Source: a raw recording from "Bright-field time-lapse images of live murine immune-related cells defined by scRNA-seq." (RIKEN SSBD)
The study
The depositors filmed single live mouse cells in bright field, then isolated each with an automated cell picker and profiled it by single-cell RNA sequencing, which gave its type. One set covers three cell lines (T cell, leukemia, hematopoietic progenitor), apparently imaged as a mixture (inferred from the file name); another covers primary blood mononuclear cells.

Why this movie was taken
It is one of many recordings in a collection pairing live-cell images with sequencing-defined types, and was not chosen for a particular event. The picked cell was typed as the hematopoietic progenitor line. No treatment, stimulus or control is recorded; medium, temperature and substrate are unknown. Greyscale transmitted light, Nikon Ti2-E, 20x objective, one focal plane; brightness is optical contrast and depends on focus, not a reporter. 30 frames, 1 min apart, 0 to 29 min. The field is a 32 x 32 µm crop, enlarged 4x to 0.08 µm per pixel with fixed contrast; no frames dropped or averaged. The crop appears re-centred on the cell in each frame (inferred), so travel across the dish cannot be read, and neighbours or debris may shift because the crop moves. Any other cell in view is of unknown type.

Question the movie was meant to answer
No specific question is recorded; what do the outline, internal texture and surroundings of this cell look like over 29 min, and do they change?

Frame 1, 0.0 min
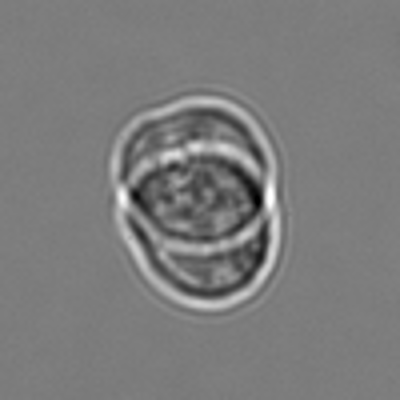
The recording follows a live mouse hematopoietic progenitor cell, typed afterwards by its RNA. Lines of this kind usually grow in suspension as rounded cells with a large nucleus and a thin rim of cytoplasm. Cortical actomyosin under the membrane sets their outline, while organelles and chromatin bend light enough to give an internal texture. With no stimulus recorded, the movie tests what such a cell does by itself over half an hour: whether it holds its shape, protrudes, blebs, divides or changes its contacts.

At the start the target looks like two rounded bodies, each about 13 µm across and offset by about 4 µm, one lying partly over the other. Their outlines cross at two bright points on the flanks, and the lens-shaped middle, about 8 µm deep and bounded by an arc from each body, would be where light passes through both. Both margins are smooth and continuous, without small blebs or long protrusions, which suggests an intact surface but does not prove viability.

Two cells, such as recent sisters or two that settled together, are the simplest reading. A single cell with one lobe lying over the rest is a real alternative: a companion recording of the same line shows offset paired outlines on what is at other times one knobbed cell. A large central nucleus alone fits the crossing outlines less well. One frame cannot decide.

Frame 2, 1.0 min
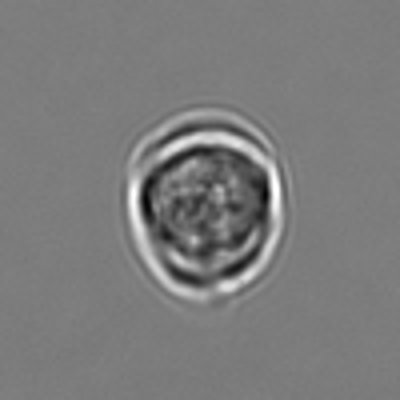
The two overlapping outlines have come to lie more nearly one above the other. In one minute the target shortened from about 17 to 15.5 µm along its long axis, its projected area fell by almost a fifth, and the shared middle deepened from about 8 to 10 µm while the exposed cap at each end shrank. The re-centred crop cannot produce this, because the two outlines moved relative to each other. It weakens the idea that the lens is a nucleus, which would hardly enlarge so much in a minute, but it does not exclude one lobed cell.

A doublet may be tipping towards the vertical, or one cell sliding over the other. Equally, one cell may be drawing an overlying lobe back towards its body and rounding up. The upper cap's margin has become fainter, as if it had thinned or shifted out of focus. Gravity, fluid motion or cortical contraction could each drive such a small movement, and the frames cannot separate them. The parts stay together, and there is no small bleb or long protrusion.

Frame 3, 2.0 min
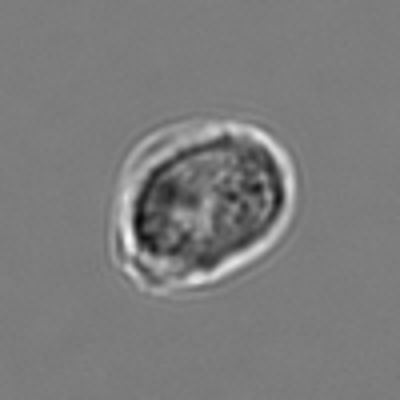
The cell, or the overlapping pair, is changing shape as well as position, which suggests an active cortex. The near-vertical oval has become an oblique one of about 16 by 12.5 µm with a straightened flank, an angular corner at its lower end, and a thin, faint crescent along one long side. Re-centring cannot turn or reshape an outline.

Two stiff spheres tipping would leave crescents at the ends of the long axis, so simple tipping now looks incomplete. Either one cell is deforming against another, or a single cell carries a thin cytoplasmic fold or veil around a thick body. Local actin assembly and actomyosin contraction could drive either, though rolling of an irregular body may contribute.

Dark granules now stand out at the rounded end opposite the corner. They may be vesicles or other organelles that moved there or came into focus. No bleb, furrow or separation is visible.

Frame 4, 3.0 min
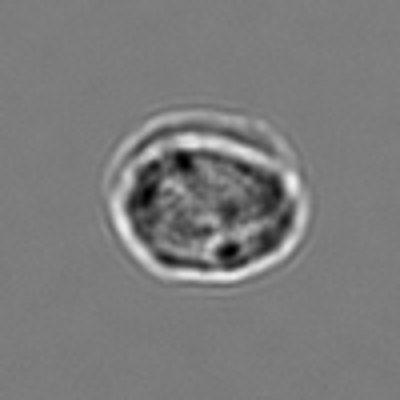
The cell continues to remodel its edge within a minute, and the corner seen at 2 min has gone. The granular body is now about 16 by 12 µm, lying nearly crosswise, with short, flattened facets along the side opposite the crescent. The crescent has widened to about 2 µm and spans almost the whole of one long side.

This crescent contains no resolvable granules, which modestly favours a thin, organelle-poor fold of one cell. Actin assembly could push out such a veil, or cytoplasm could fill a broad bleb where membrane has lifted off the cortex; the thick inner margin would then be the edge of the organelle-filled body. A second, partly hidden cell remains possible, because the two outlines still meet at a bright point on one flank.

The fine granule cluster is no longer distinct, and larger dark spots lie near the margin. Cell rolling, organelle movement or focus could explain this, so I cannot follow individual vesicles. No furrow or separation is visible.

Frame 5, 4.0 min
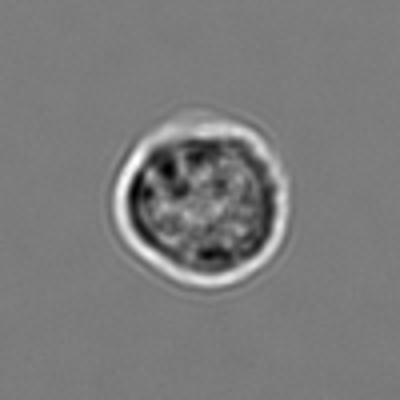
The cell has rounded up and drawn in most of its crescent, as expected when cortical actomyosin contracts and pulls a veil or broad bleb back towards the body. The 16 by 12 µm oval is now nearly circular, about 13 to 14 µm across. Only a small faint cap, about 1 µm high, remains on the former crescent side, and the bright crossing point on the flank has gone. Bleb retraction in other cells takes about a minute or two, so the speed fits.

A single continuous outline favours one cell, but does not settle it: two 13 µm bodies stacked vertically would also look like one disc, so the tipping account from 1 min remains possible. Rolling could likewise hide a fold beneath the body.

Several dark spots now cluster in the quadrant beside the remnant, with another at the opposite margin. They may be vesicles, but I cannot match them to those at 3 min. The margin remains unbroken, with no furrow.

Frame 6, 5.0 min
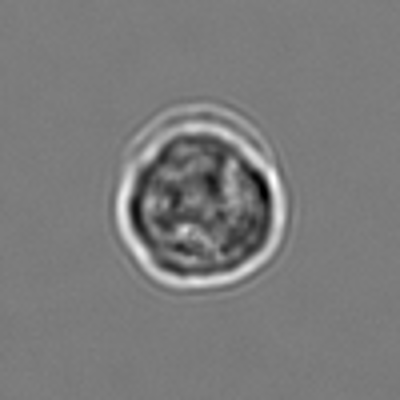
The cell has pushed its edge out again, so the retraction at 4 min was only brief. The small cap has become a distinct crescent about 1.5 µm deep, spanning nearly 12 µm of the same side, while the body stays about 13 µm across. A repeat at one site suggests a locally weak or actively protruding cortex: cytoplasm may refill a broad bleb, or actin may extend a thin veil.

The body's margin draws in beneath the crescent, with a shoulder at each end where the outer arc rejoins the outline. This fits membrane lifted clear of an organelle-filled body, and the crescent again contains no resolvable granules. However, the arc curves almost as gently as the body itself, so an equal-sized second cell emerging from beneath, or rolling that exposes a hidden fold, remains possible.

The dark cluster beside the remnant has dispersed or left focus, and a brighter arc crosses the opposite half. Organelle movement or rotation could explain this. No furrow is visible.

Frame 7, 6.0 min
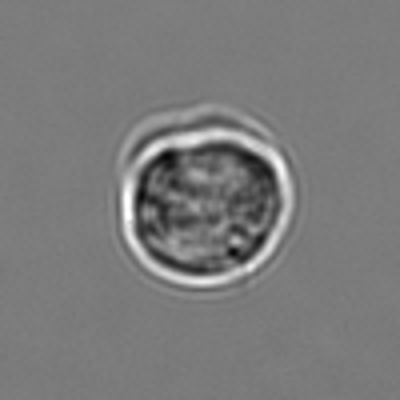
The cell keeps its protrusion for a second minute but reshapes it, as a flexible edge under uneven local tension would. The single arc has become two shallow lobes meeting at a notch, still about 12 µm across and now nearer 2 µm deep. The thick margin beneath has a dent almost opposite the notch, so the two edges seem to deform together.

This favours a thin veil or a pair of neighbouring blebs on one cell over the smooth rim of a second round cell, though a soft neighbour pressed against the body could also buckle. Cortical actomyosin may be pulling the membrane in at the notch, or a remaining membrane-to-cortex attachment may be holding it there while cytoplasm or actin pushes out either side.

The bright internal arc is gone, and a compact dark spot with a bright neighbour now lies near the opposite margin, perhaps a vesicle that moved or came into focus. The thick margin remains continuous, with no sign of division.

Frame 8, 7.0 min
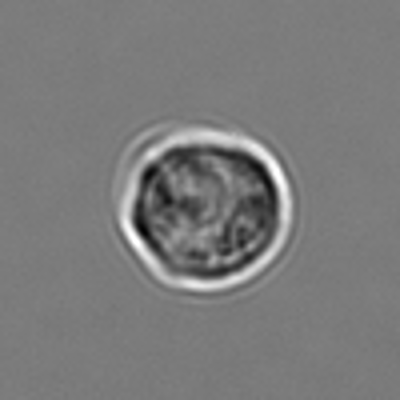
The cell has drawn in most of its protrusion for a second time, probably by cortical actomyosin contraction pulling loose membrane back onto the body. The lobe on one side of the notch has merged with the thick margin. The other survives as a faint crescent, about 1 µm deep, at that end of the former site. Notch and underlying dent have smoothed out together, consistent with coupled edges on one cell. Extension, retraction, renewed extension and renewed retraction over about five minutes look more like a dynamic edge than one-way tipping, although a rocking neighbour or rolling cell could also hide and expose an edge.

Just beyond the remnant, the body has gained a straight facet about 6 µm long, with a blunt corner at each end. Local cortical tension may be flattening it, or the cell may have turned.

The dark-and-bright spot pair has given way to several granules in the same region, while faint curved lines near the centre might be a nuclear edge. The body stays about 13 µm across, without a furrow.

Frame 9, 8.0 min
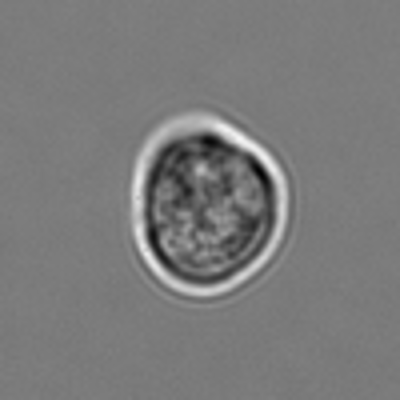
The cell has changed from nearly round to a blunt egg, about 15 by 12.5 µm, with little change in projected area. This suggests that it is redistributing its contents under uneven cortical tension rather than swelling. The faint crescent is no longer separate. At the narrower end, partly overlapping its former site, the body's rim has broadened into a smooth, granule-free cap about 2 µm thick. Cytoplasm may be filling a low, broad bleb there, or the veil may have folded against the body; an edge tilted out of focus would also look thick.

Beside the cap the margin dips to a shallow, straightened shoulder, perhaps where the cortex is pulling inwards. The facet seen at 7 min has rounded out, so it was short-lived, although rolling could explain both changes.

The interior is now more evenly granular, and the curved lines I tentatively called a nuclear edge are gone, so that identification is weak. The single continuous outline modestly favours one cell, but a hidden neighbour is not excluded.

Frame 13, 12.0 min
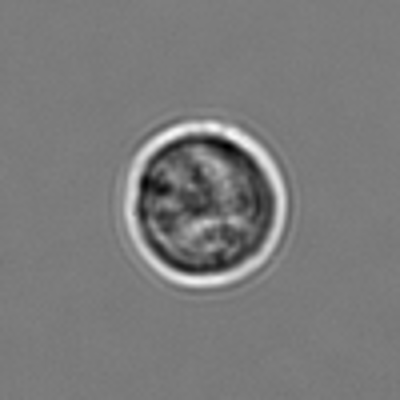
The cell rounded up within the first minute, sent out one more short-lived veil or broad bleb, and drew it back in. The egg-shaped body with its thick cap became a disc about 13 µm across by 9 min. At 10 min the rim blurred and widened on the former cap side, and by 11 min a granule-free crescent about 1.5 µm deep stood over a flattened stretch of margin. By 12 min it had gone, leaving an even rim.

Recurrence on one side, with retraction in about a minute, fits a locally weak cortex that lets membrane lift off and is then rebuilt by actomyosin. Repeated returns to a single 13 µm disc with one clean rim favour one cell over two stacked ones, though rolling could still hide a fold.

Inside, the texture has become coarser and patchier. A bright curved line ran just inside the margin opposite the crescent at 10 and 11 min and was gone at 12 min; it may be a nuclear edge, a fold or an optical line from a leaning body. A dark spot, possibly one vesicle, stays in the same quadrant from 9 min and ends nearer the margin, which would suggest slow transport or modest rotation. No furrow appears.

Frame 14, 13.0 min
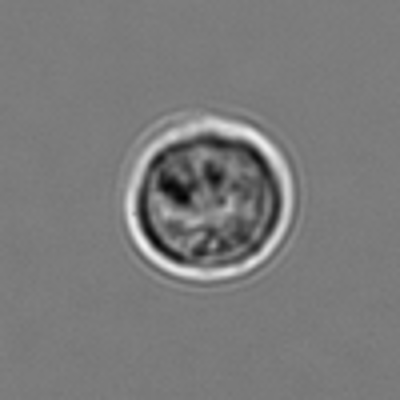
The cell has begun to deform its edge again within a minute of rounding up, so the even rim at 12 min was only a pause. Along one side the dark inner margin has flattened over several micrometres, and the bright rim above it has become broader and fainter, with a blunt peak. This could be membrane starting to lift off a locally weakened cortex, or actin pushing out a low veil. It is shallower than the earlier crescents, and tilt or focus could exaggerate it. The rest of the outline stays round, about 13 µm across, with no furrow.

Inside, the dark spot near the margin has given way to a larger elongated patch, about 3 by 1 µm and roughly 1 µm further in, with a second dark spot beside it. Vesicles may have clustered, or the cell may have rolled or shifted in focus. The outward transport I suggested at 12 min therefore looks doubtful.

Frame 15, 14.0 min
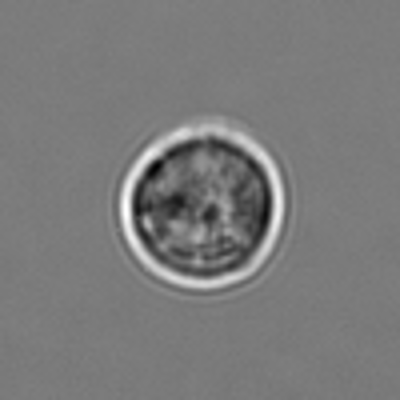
The cell has pulled its deformed edge nearly round again, so the lifting at 13 min stayed shallow and did not grow into another full crescent. The flattened stretch of margin now bows outwards, and the cell remains about 13 µm across, which fits the cortex regaining even tension without a visible change in size. A faint, granule-free cap remains at the middle of that site, about 4 µm wide and less than 1 µm high, where the bright rim is thinner and broken. It could be a small remnant or a new bleb starting; one frame cannot tell, and focus could soften it.

Inside, the large dark patch has broken up or left focus. One dark spot now sits against the margin, and two fainter ones lie deeper, perhaps the 13 min pair shifted by 1 to 3 µm away from the cap. Modest rolling or vesicle movement could do this. Short curved lines run parallel to the opposite margin, possibly a nuclear edge or membrane fold, but similar lines vanished at 8 min. No furrow is visible.

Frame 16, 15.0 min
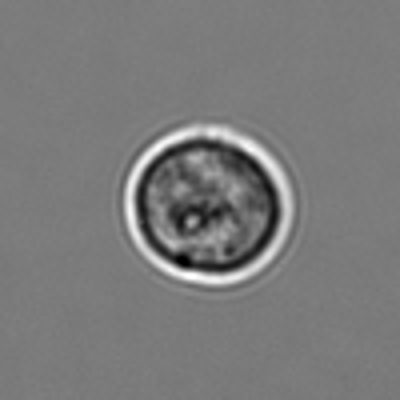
The cell has drawn in the last of its cap, so that cap was more likely a shrinking remnant than a new bleb. The cortex again encloses the body in a continuous edge, slightly oval at about 13.5 by 13 µm, with only a blunt, uneven bump in the rim at the former site. No furrow is visible, and uniform swelling is not evident.

Inside, the pattern has changed more than the outline. The margin spot and curved lines are gone, so the nuclear-edge reading is again unsupported. A compact dark spot now sits at the margin farther from the cap, beside a slightly flattened edge, and a bright centre about 1 µm wide within a dark ring has appeared near mid-cell. The ring could be a vacuole, vesicle or nucleolus, but a focus shift could produce it.

If the margin spots were one vesicle, it moved about 7 to 8 µm. The bump stayed in place, which argues against simple in-plane rotation; rolling or different organelles coming into focus seems likelier.

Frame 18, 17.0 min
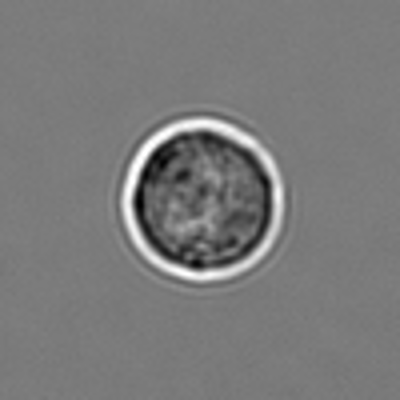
The cell lifted its edge once more at the usual site and drew it back, so that side remains the active part of its cortex. By 16 min the rim there had broadened and faded over about 7 to 8 µm, above a flattened margin with a shoulder at each end. By 17 min it was sharp and even again around a disc about 13 µm across. As at 13 min, this was a low lift rather than a full crescent, so membrane may now detach less far before actomyosin recovers it, though tilt or focus could hide its height. A straight facet about 4 µm long remains at one end of the site, perhaps where the cortex is still pulling.

The bright-centred ring was gone by 16 min, so a lasting vacuole or nucleolus has little support. A dark patch beside one flank became several spots nearer the former cap, about 2 µm away, by vesicle movement or rolling. A dark spot lies about 1 µm from its 15 min position, but its absence at 16 min leaves identity uncertain. No furrow is visible.

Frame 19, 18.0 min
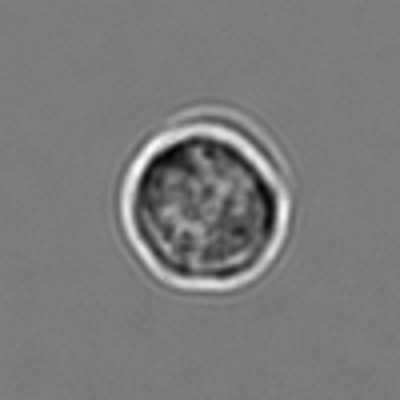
The cell has pushed out a full crescent again at its usual site, so my suggestion at 17 min that membrane now detaches less far was wrong. A faint, granule-free arc spans about 11 µm and stands 1 to 1.5 µm off the body. The straight facet has lengthened beneath it and ends in a shoulder where the arc rejoins the outline. This again fits membrane lifting off a weak cortex, or an actin-driven veil, while the organelle-filled body is held in underneath.

Tension now seems uneven around the whole cell: the opposite side has also become faceted, with two straight stretches, although the body stays about 13.5 µm across. Rolling could contribute.

Bright curved lines run about 1 µm inside that opposite margin. Similar lines at 14 min also accompanied a cap, so cell tilt or focus may reveal both; a nuclear edge or membrane fold remains a guess. The dark margin spot is no longer distinct, and no furrow is visible.

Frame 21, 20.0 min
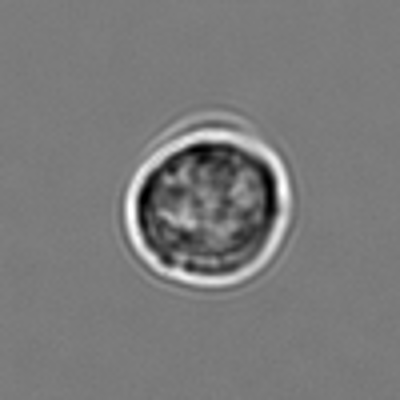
The protrusion has not retracted this time; it has moved around the cell. By 19 min the crescent had shifted about 6 µm along the margin onto the neighbouring flank, while the body lengthened obliquely. By 20 min it had swung partly back and shortened to about 9 µm, still 1 to 1.5 µm deep, over a body of about 13 by 12.5 µm. A bleb could travel this way if membrane peels off the cortex at one end and is reattached at the other, but rolling or a rocking neighbour would also shift the arc.

A bright curved line has persisted about 1 to 1.5 µm inside the margin, roughly opposite the crescent. An overlapping second cell of similar size would produce this pairing. It is not specific, however: in a companion recording of the same line, one polarised cell that pulls in its knob shows the same outer crescent and opposite inner line. In a single cell, a leaning body or an off-centre nucleus might give both.

A small notch near that line, flanked by dark spots at 20 min, may be local cortical pulling or a fold. No furrow or separation is visible.

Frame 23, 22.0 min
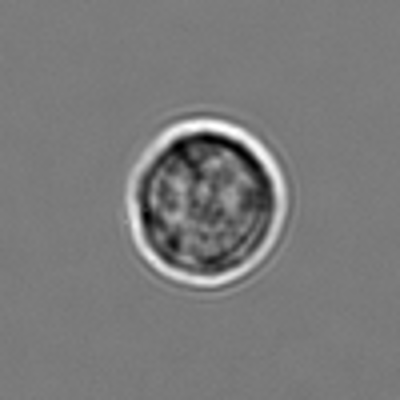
The cell has drawn its travelling protrusion back in, ending the longest excursion of the edge since rounding up at 17 min. By 21 min the crescent had faded and shortened to a low cap, and by 22 min one continuous rim enclosed a body of about 13.5 by 12.5 µm. The body's margin bowed outwards as the cap shrank, as expected if actomyosin rebuilt under loose membrane and evened out cortical tension; rolling could also hide a fold. A straight, fainter stretch beside the former site suggests that tension is still uneven.

The notch opposite first widened into a shallow dent beside a blunt corner, then smoothed out, so it was probably transient cortical pulling rather than a fixed fold.

Curved lines still run inside the margin, now along one flank, although no crescent remains. The line is therefore not simply the other half of the crescent; a nuclear edge, membrane fold or diffraction from the rim could produce it. No furrow is visible.

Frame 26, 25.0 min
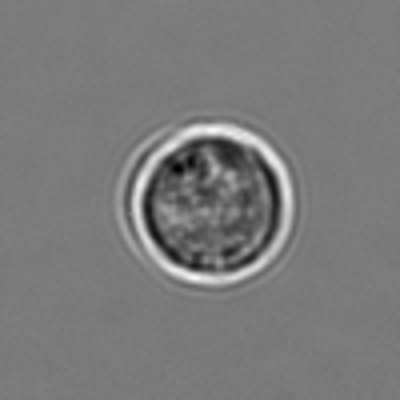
The cell raised a new crescent within a minute of rounding up, and its protruding edge then changed sides. At 23 min the arc spanned about 10 µm over a flattened body. By 24 min it had shortened and shifted about 5 µm along the margin, beside a blunt corner. By 25 min a crescent about 1 µm deep stood on the other flank, roughly 12 µm back around the rim, while the body became nearly round again at about 13 µm. The last step may be one retraction and a fresh protrusion, or rapid travel. Either way, a single weak cortical patch no longer explains the activity.

The interior barely turned while this happened. Its overall pattern rotated by no more than about 10° in either minute, and a dark patch, later two compact spots, stayed in roughly the same sector, whereas the crescent moved by about 40° and then 100°. Simple in-plane rotation of the cell is therefore unlikely, and remodelling of the edge itself fits better. Faint inner lines again lay roughly opposite each crescent, which suits an off-centre nucleus or a leaning body in one cell as well as a rocking second cell. No furrow or separation is visible.

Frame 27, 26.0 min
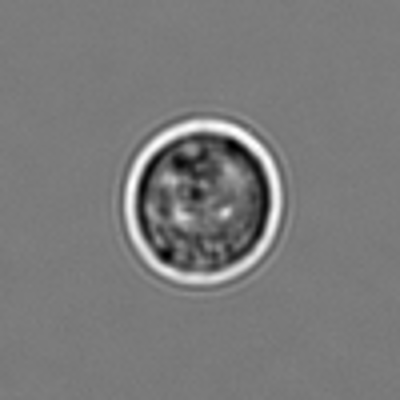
The cell has drawn its new crescent back in within a minute, so retraction is as quick on this flank as at the former site. A cortex that can rebuild beneath loose membrane around much of the cell would explain this better than one specialised patch, although rolling could still tuck a fold underneath. One even rim now encloses a slightly oval body of about 13.3 by 12.6 µm, with no visible swelling. The blunt corner has largely smoothed out, as expected if cortical tension has evened.

The interior has changed more than the outline. One dark spot of the former pair may persist in the same sector, merged into a patch, while others appear near mid-cell and at two places on the margin, with two bright spots near the centre. So much change in a minute suggests rolling or a new focal level more than vesicle traffic alone. The inner line opposite the lost crescent has faded to a short trace, which again links the two without deciding between one cell and two. No furrow is visible.

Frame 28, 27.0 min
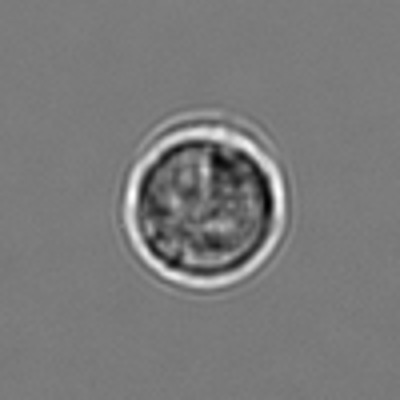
The cell has lifted its edge again within a minute of rounding up, so the smooth outline at 26 min was another brief pause. A granule-free crescent spans about 11 µm and stands about 1 µm off the body. Because a faint optical halo surrounds the whole cell, the stronger evidence is the margin beneath, which has flattened into facets with a shoulder at each end. The body has shortened slightly towards the opposite side, to about 12.8 µm, as if cytoplasm or a thin actin-rich veil had moved out from under a weakened cortex.

The curved inner line has returned about 1 µm inside the margin directly opposite. It often accompanies a crescent but has also appeared without one, so it does not decide between an off-centre nucleus, a leaning body and an overlapping second cell.

The interior cannot be followed with confidence. A dark spot against the opposite flank may have persisted, shifting less than 1 µm beside a small dent, which would mean little rolling; yet the dark patch near the active side now lies about 3 µm farther round, as if the contents had turned by some 45°. Vesicle movement, a turning interior or a new focal level could each explain the mismatch. No furrow is visible.

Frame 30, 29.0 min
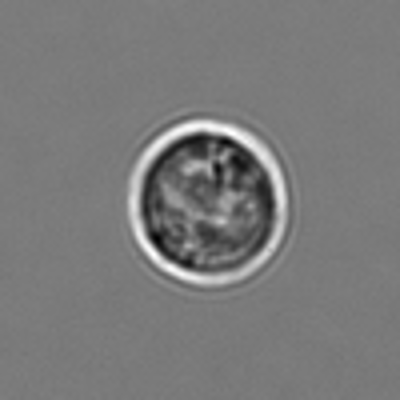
The cell draws its crescent back in over two minutes and ends the recording rounded. At 28 min the arc has sunk into a broad, faint rim over a margin that still has a straight facet. By 29 min the rim is even and the body bows out there, measuring about 13.5 by 12.7 µm. Actomyosin rebuilding under loose membrane would explain this order. A small dent on the opposite flank, beside a dark patch at 28 min, also smooths out, as if cortical tension had evened.

Dark patches near the former crescent and on the opposite flank keep their sectors, so extensive rolling is unlikely here, although the mid-cell texture changes. Faint inner lines outlast the crescent, so they are not simply its counterpart.

Over 29 min the edge repeatedly lifts and returns to about 13 µm without a furrow or separation. This favours one cell with a restless cortex, but does not exclude a hidden neighbour or distinguish blebs from actin-driven veils.

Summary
The recording shows a live hematopoietic progenitor that most likely is one cell with a restless edge, although a second cell is not excluded. At 0 min two similar rounded outlines, offset by about 4 µm, cross at bright flank points in a 17 µm-long figure. By 4 min they have collapsed to a disc about 13 µm across, the size of single cells in companion recordings. Faint, granule-free crescents then rise and vanish within one to a few minutes (5–7, 11, 18–21, 23–25 and 27 min), with low lifts at 13 and 16 min, mostly on one side. At 25 min a crescent is on another flank.

One cell's membrane may lift as a broad bleb or actin veil and be drawn back by cortical actomyosin, or a hidden neighbour may rock in and out of view. The crossing outlines at 0 min favour two bodies. Against a lasting stack, the rim returns to one clean disc at 9, 12, 17, 26 and 29 min, and a companion cell of the same line shows similar paired outlines when it pulls in its knob. Flattened margins under the crescents suggest a deformable edge. At 23–25 min the crescent moves about 40° and then 100° while the interior turns by 10° or less, so simple in-plane rotation does not explain it. The movie shows no furrow, separation or sustained swelling.

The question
Partly answered. The outline clearly changes, from overlapping bodies at 0 min to a disc with a crescent at 5 and 20 min, a low edge lift at 13 min, and a smooth, nearly round rim at 29 min. The internal texture stays granular, but dark patches and curved lines rearrange between frames. At one frame per minute and one focal plane, organelle movement mostly cannot be separated from rolling or focus. The surroundings stay empty, apart from a possible partner at the start. The frames cannot settle whether one or two cells produce the first images, which body would then have been sequenced, or whether the behaviour is typical. The intact margin suggests survival but does not prove viability.

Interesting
1. The opening figure may be a lobed single cell or a doublet. If two cells, they could be adherent or recent sisters, and a picked pair could mix two transcriptomes. One cell is favoured by the later frames; sisterhood is a guess. A focus stack with membrane and DNA dyes, imaged through picking, plus doublet scoring of the RNA, would test this.

2. The crescent recurs mostly on one side, then shifts at 25 min. This could mean a polarised, restless cortex or a tethered partner rocking. The recurrence is certain, the cause is not. Growing blebs are initially without filamentous actin and are pulled back once a cortex reforms [PMC3989058], over one to two minutes [PMC4632591], which fits the speed here. Fast imaging of membrane and F-actin would separate blebs from actin-filled veils; blebbistatin should reduce blebbing, while rocking of a passive pair should persist.

3. The figure becomes compact within four minutes and does not open again. One cell withdrawing a lobe explains this simply; a free upright pair should be unstable under gravity, unless adhesion, confinement or substrate contact holds it. Confidence is moderate. Side-view or confocal imaging on non-adhesive and adhesive surfaces, with adhesion blocking, would test this.

